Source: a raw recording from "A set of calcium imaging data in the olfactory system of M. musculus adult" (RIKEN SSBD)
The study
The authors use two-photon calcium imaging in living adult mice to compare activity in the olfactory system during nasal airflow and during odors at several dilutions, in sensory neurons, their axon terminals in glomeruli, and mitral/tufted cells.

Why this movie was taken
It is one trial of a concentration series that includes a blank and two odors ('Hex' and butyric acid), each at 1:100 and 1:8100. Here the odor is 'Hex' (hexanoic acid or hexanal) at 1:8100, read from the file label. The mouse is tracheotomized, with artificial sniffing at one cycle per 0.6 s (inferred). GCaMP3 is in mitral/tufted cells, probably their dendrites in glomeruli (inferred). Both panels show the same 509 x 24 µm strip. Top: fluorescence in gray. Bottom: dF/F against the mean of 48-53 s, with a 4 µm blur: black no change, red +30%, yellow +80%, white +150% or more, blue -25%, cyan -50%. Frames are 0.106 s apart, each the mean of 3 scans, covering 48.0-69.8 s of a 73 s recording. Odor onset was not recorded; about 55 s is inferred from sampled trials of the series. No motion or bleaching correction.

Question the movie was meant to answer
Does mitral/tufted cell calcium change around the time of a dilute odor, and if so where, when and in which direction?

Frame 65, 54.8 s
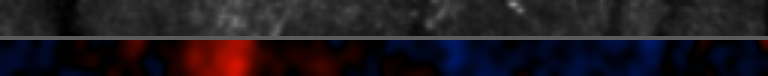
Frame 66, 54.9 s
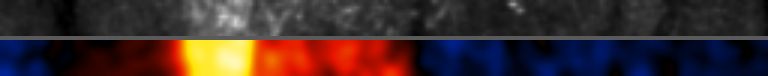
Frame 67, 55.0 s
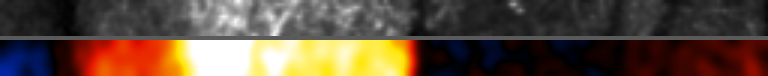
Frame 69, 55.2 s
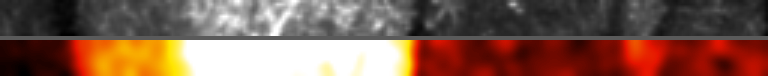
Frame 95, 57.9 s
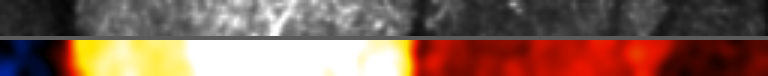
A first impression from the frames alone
Odor advances the band's phase in the sniff, and the lead shrinks again as the response weakens. Measured in the notes: before odor the band and broad stretch peak almost together. The odor response starts while other regions are in their sniff trough. During odor the band leads the third region by about 0.05 s, the neighbor by about 0.1 s and the broad stretch by about 0.15 s; late in the movie the lead over the broad stretch is about 0.03 s. The third region and the neighbor lie on opposite sides of the band and have different lags, so this order is not a wave spreading in one direction. Inference: input strength or receptor affinity may set phase. Established: mitral/tufted spike timing in the sniff can carry odor information. The frame interval is about 0.1 s and GCaMP3 kinetics depend on amplitude, so part of the shift could be instrumental.

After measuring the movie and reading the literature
Odor shifts sniff timing; timing resets at offset
In one mouse, two of three strongly responding patches of the olfactory bulb peaked earlier in each artificial sniff during a smell, and the one patch that kept pulsing afterwards stepped back to a later time near the end of the smell, with pulses still just as large.

Several things this claim needs could not be run: there is no airflow or valve record, no spike or fast-indicator data, no second mouse and no test of axial motion. What follows is therefore timing between territories in one strip of one mouse.

The strip shows mitral/tufted glomerular territories pulsing with a 0.6 s artificial sniff. Before 'Hex' 1:8100 the band peaks with the broad stretch; during odor it leads by 152 ms, its left neighbor by 100 ms and its right neighbor by 55 ms, as the first reader measured. Averaging and display coding do not create such shifts: injected shifts of 0, 80 and 150 ms were recovered within 1 ms on average.

Two corrections are needed. The broad stretch itself moves later by about 40 ms. Against their own pre-odor phases, 2 of 7 regions advance clearly (band and left neighbor, 120 ms each), and the right neighbor, the strongest responder, barely moves. And the lead does not mainly shrink as the response weakens: one step at 60.8 s, about when the other responses collapse, explains band phase far better than amplitude or mean in both Hex movies. Modulation is 0.53 on both sides of the step. Some gradual change remains.

The same order and step occur in Hex 1:100; the blank shows 0 of 7 regions advancing more than 50 ms. Butyric acid 1:100 advances the left neighbor but not the band, so the pattern is odor-dependent. Against this reading, in that trial five regions move later together by about 100-116 ms, so the sniff clock may itself shift on odor delivery. The band's pre-odor phase is weak and variable, and it is matched after odor in only 1 of 2 Hex trials.

GCaMP3 saturation can advance peaks, but models constrained to the band's measured means and modulations give at most 25 ms at the step and 49 ms from pre-odor to odor, below the ~80 and ~115 ms seen. Two adjacent territories with equal signals peak 109 ms apart.

Phase advance during odor is known: putative mitral cells do it (PMC7378796), and phase coding is in the title of the probable source, Iwata et al. 2017, which I could not open. The reader's idea that input strength or affinity sets phase is not supported here. Left open is why one glomerulus keeps odor-sized pulses after the odor at a later phase. Lingering odor and airflow-gated excitability both fit; an odor sensor at the nose, an airflow trace and more mice would separate them.

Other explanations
1. GCaMP3 nonlinearity. Sole cause ~5%, contribution of 10-40 ms ~40%. Against the reading: in an unconstrained toy simulation with fixed input timing, saturating drive advanced peaks by up to ~110 ms. When the model must reproduce the band's actual means and modulations, 21 of 32 parameter sets fit and predict only 0-25 ms for the odor-to-post step and 4-49 ms for pre-to-odor, against ~80 and ~115 ms measured. Subtracting a linear decay leaves the step at ~109 ms in Hex 1:8100.
2. Sampling, 3-scan averaging, gamma or 8-bit coding: simulated movies with injected shifts of 0, 80, 150 ms returned 0.2, 80.2, 150.2 ms (SD ~4). They could not have produced it. The 48-69.8 s excerpt limits only how long the after-response is followed. Light bleed between territories was not simulated.
3. Moving reference / sniff clock: real. Accounts for ~40 ms of the lead over broad in Hex 1:8100; in Bua 1:100 it dominates.
4. Lateral motion: <3%; sniff-locked shift 0.043 native px before and 0.033 during odor.
5. After-response from residual odor at lower concentration (~40%) or persistent excitability gated by airflow (~45%): not separated.
6. One-way travelling wave: excluded by order in space.

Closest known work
Nearest opened: PMC7378796 (passages). Same: putative mitral cells advance spikes in the sniff during excitatory odor responses, graded with evoked rate (268.6 to 206.7 ms, anesthetized); tufted cells do not; it cites Fukunaga 2012 and Igarashi 2012. Differs: whole-cell recording, natural breathing; the passages read say nothing of an offset step. Left as possibly new: only the step at offset with modulation preserved (one glomerulus, 2 trials).
PMC12236928 (passages opened): odor-specific glomerular activation order, stable across concentration for the earliest. Differs: awake, 1 s odor.
PMC6325545 (passages opened): M/T latency varies with sniff duration. Differs: not odor on/off.
PMC6597857 (abstract and passages): two-photon inhalation-linked M/T timing with artificial inhalation. Differs: nothing on reversal in passages read.
PMC3610170 (passages opened): GCaMP2 M/T imaging, offset responses tied to sniff bursts; no phase step in passages read.
Iwata et al. 2017: not opened.

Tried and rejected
Broad stretch as clock: it moves during odor. Left glomerulus during odor as clock: it moves +17 to +20 ms in Hex and +115 ms in Bua 1:100, so only its pre/post phase was used. 'Lead scales with amplitude' as main account: beaten by a step in both Hex movies despite within-post correlations. Indicator kinetics, lateral motion, averaging, gamma, frame duplication, saturation as sole causes. Earlier statement that the band returns to its pre-odor phase: narrowed to 1 of 2 trials. Search for odor-afterimage papers found no match.

